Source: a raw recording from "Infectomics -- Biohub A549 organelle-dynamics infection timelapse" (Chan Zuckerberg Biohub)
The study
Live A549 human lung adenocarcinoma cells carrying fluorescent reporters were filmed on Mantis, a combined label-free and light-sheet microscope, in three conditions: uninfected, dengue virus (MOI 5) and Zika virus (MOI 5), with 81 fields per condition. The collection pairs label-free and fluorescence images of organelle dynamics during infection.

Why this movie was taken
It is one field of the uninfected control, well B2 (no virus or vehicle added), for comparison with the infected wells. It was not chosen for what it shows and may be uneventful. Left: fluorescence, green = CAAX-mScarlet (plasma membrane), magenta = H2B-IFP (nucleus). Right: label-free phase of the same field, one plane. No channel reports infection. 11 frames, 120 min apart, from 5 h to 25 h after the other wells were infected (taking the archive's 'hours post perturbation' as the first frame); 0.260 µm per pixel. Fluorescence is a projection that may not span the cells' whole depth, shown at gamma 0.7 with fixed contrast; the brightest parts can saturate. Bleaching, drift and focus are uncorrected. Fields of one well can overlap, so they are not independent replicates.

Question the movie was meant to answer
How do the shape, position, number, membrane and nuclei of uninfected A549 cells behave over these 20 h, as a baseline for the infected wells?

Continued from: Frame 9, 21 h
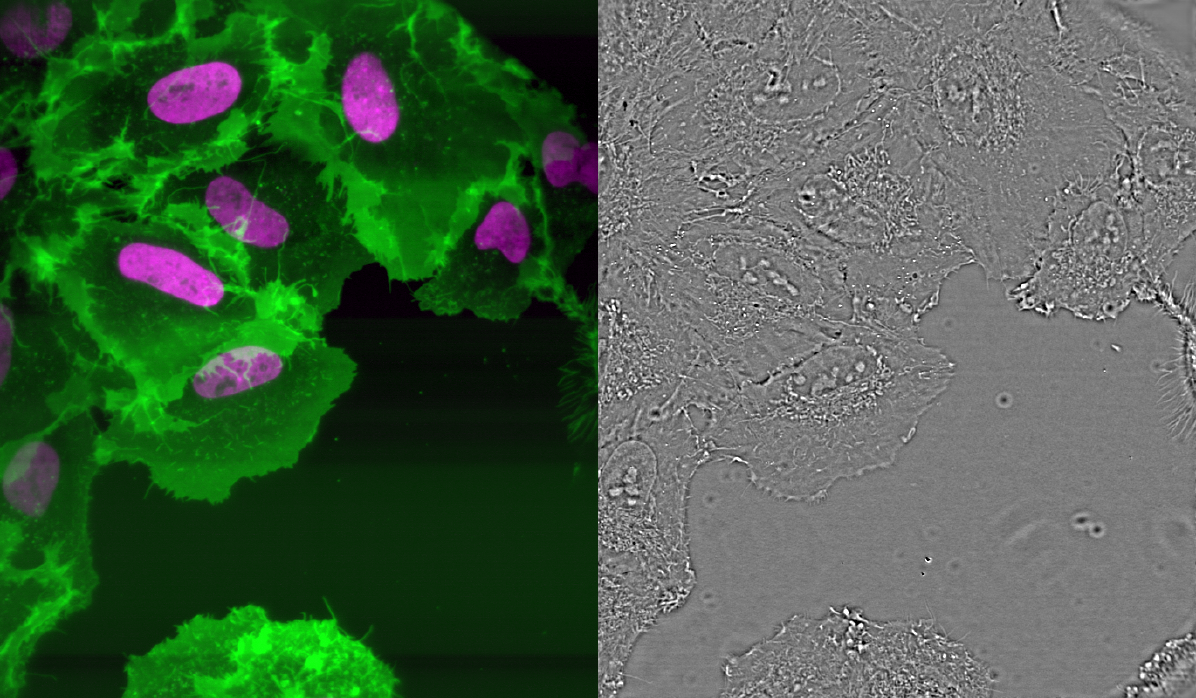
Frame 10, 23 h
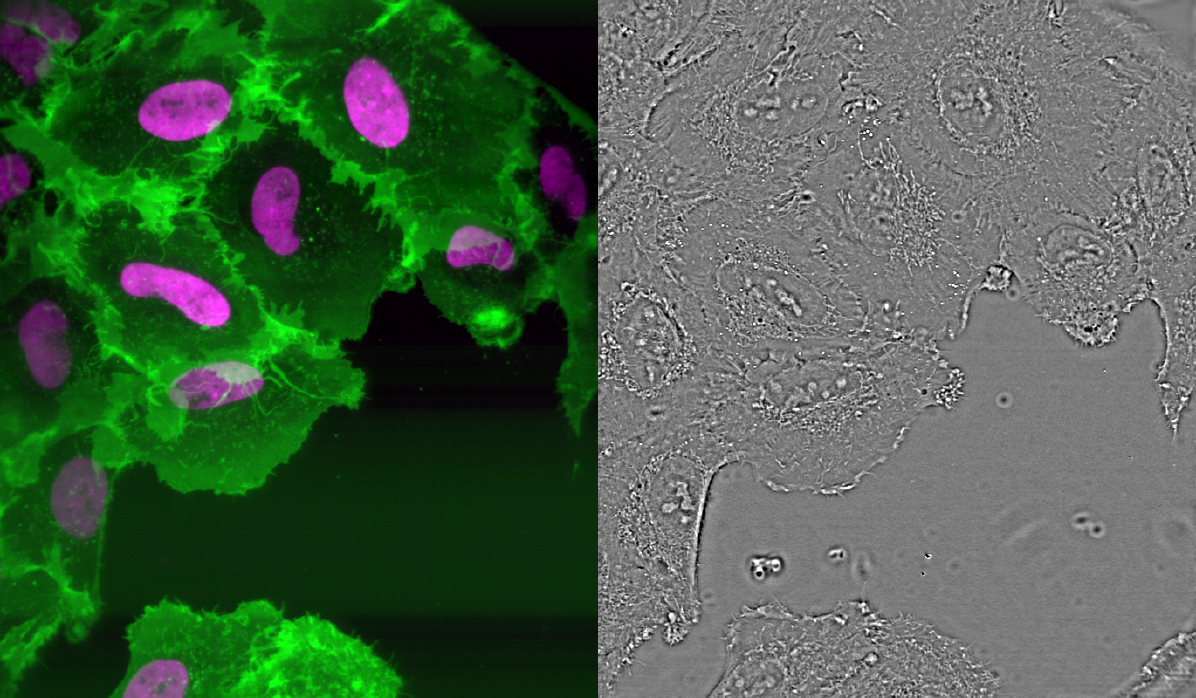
The outer cell is reclaiming ground that the fan-shaped cell took by 21 h, so overlap here is reversible rather than steadily increasing. The fan's broad tongue has drawn back to a narrow, serrated seam. The outer cell has widened up to it, and the membrane fingers that crossed its nucleus are gone. Yet that nucleus has bent into a kidney shape, so overlying membrane alone does not explain bending; cytoskeletal forces probably contribute. The larger cell's nucleus has also curved. In both, the granular organelles seen in phase crowd the hollow side, where the microtubule-organising centre may also sit.

Overlap persists elsewhere: sheets now reach the lower cell's nucleus from two sides, and long fingers run toward its newly ruffled tip. The probable daughter has lost much of its exposed lamella as a neighbour's sheet covers half its nucleus, leaving one compact ruffle at its free edge.

At the opposite margin, a lamella has extended over the fibre brush, perhaps using its remaining adhesions. The flank cell's free edge has become a smooth arc, suggesting contractile tension, while its nucleus moved outward. Beside the isolated cell, the newcomer's own nucleus has come into view under its flat sheet, which supports reading it as a separate cell. No mitosis is visible.

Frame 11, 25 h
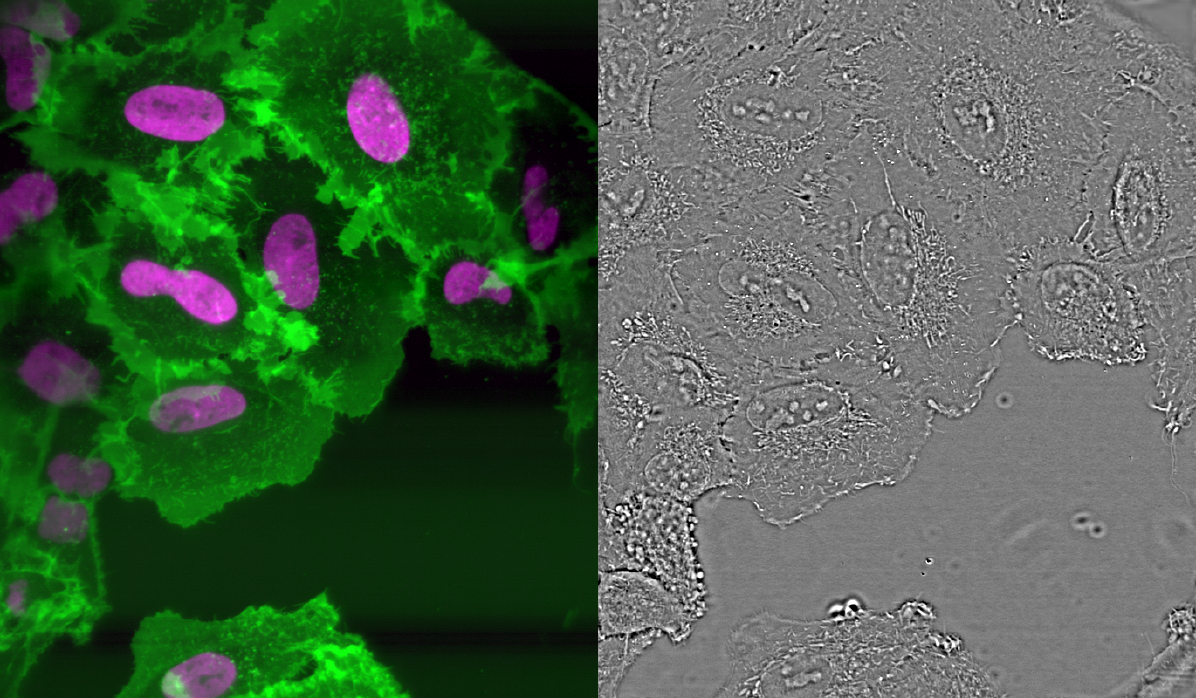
The outer and lower cells are advancing into the gap, their spiky edges becoming broad, smooth lamellae, probably through sustained actin assembly. The outer cell's nucleus has followed by about half a nuclear length and relaxed from kidney to oval. Nuclear shapes elsewhere go the other way: the larger cell's nucleus is pinched, with organelles packed against both sides of its waist, and so is that of the probable daughter, whose compact ruffle has flattened into a wide, spiky margin. Neighbouring sheets have partly left the daughter's and the lower cell's nuclei, while new blades extend over the outer cell, so overlap keeps shifting.

The flank cell has probably divided: two small, dim nuclei flank the old one's position, each about half its area and with nearly equal H2B. The daughters differ: one is already flat, while the other stays thick and granular in phase, with a beaded edge, consistent with recent exit from mitosis. No condensed chromosomes were caught, so overlap by an incoming cell remains possible.

As a baseline, marked nuclear lobulation, shifting overlap, migration and probable division all occur here without added virus.

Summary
A549 cells exchange territory by actin-driven protrusion, adhesion and rear retraction, while nuclei move and deform with them. At 5 h a broad lamellar cell with a bilobed nucleus bordered the island; by 7 h two smaller cells stood there, probably sisters, and they spread apart through 11 h. A second cell entered at 9 h, broke from its neighbour by 13 h, and migrated along shedding retraction fibres. It touched the fan-shaped cell at 15 h and spread at 17 h. By 19 h two compact cells replaced it, probably after division, and one respread by 21 h. Meanwhile the island loosened at 9 h, reconnected at 11 h and closed its upper gap by 15 h. Contacts remained dynamic: CAAX-rich sheets crossed neighbours' nuclei, most clearly at 21–23 h, then partly withdrew. By 25 h the border cells had advanced on broad lamellae, and a flank cell had probably divided. The isolated cell stayed put; a newcomer spread against it from 17 h.

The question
Partly answered. Shape, position and membrane behaviour are clear: edges switch between ruffle, lamella and fibres within two hours (13–19 h), motility varies widely between cells, and contacts form and reverse (9–11 h, 21–25 h). Nuclei change between lobed and oval in both directions (5, 11, 25 h). Nuclei in view rise from roughly six to fifteen, through entry at the field's margins and probably division, in proportions that cannot be separated. Division is probable at 7, 19 and 25 h, when one nucleus was replaced by two smaller ones; H2B was split nearly evenly at 7 and 25 h. No condensed chromosomes or clear cell death were caught. Other uninfected fields of this well do show separating chromosomes, so the reporter can reveal them, but two-hour steps miss most. One field without tracked cells cannot give rates, or show how infected cells differ.

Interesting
1. Nuclear lobes come and go. The larger cell's smooth nucleus at 21 h is curved at 23 h and has a waist in H2B at 25 h, and phase shows organelles packed against the hollow, then against both sides of the waist. This could mean cytoskeletal squeezing, perhaps by fibres around the microtubule-organising centre; organelles might instead simply fill the space. Change in shape: confident; cause: unsure. Test with lamin, actin and microtubule labels in 3D, and inhibition of myosin or microtubules.

2. Cells reaching contact keep extending membrane across neighbours, suggesting incomplete contact inhibition. Overlap is fairly likely, but whether sheets pass above or below is unknown. Test by mixing cells with two membrane colours and imaging E-cadherin.

3. The migrant's tail fibre still ended at the same spot after its probable division (17–19 h), and one daughter had respread by 21 h. In other cultured cells, retraction fibres carry a memory of the mother's footprint and guide respreading, which oncogenic Ras disrupts by severing them (PMC7614879). Division: moderately sure; guidance here: speculative. Test with imaging every few minutes, integrin labelling and laser cutting of fibres.

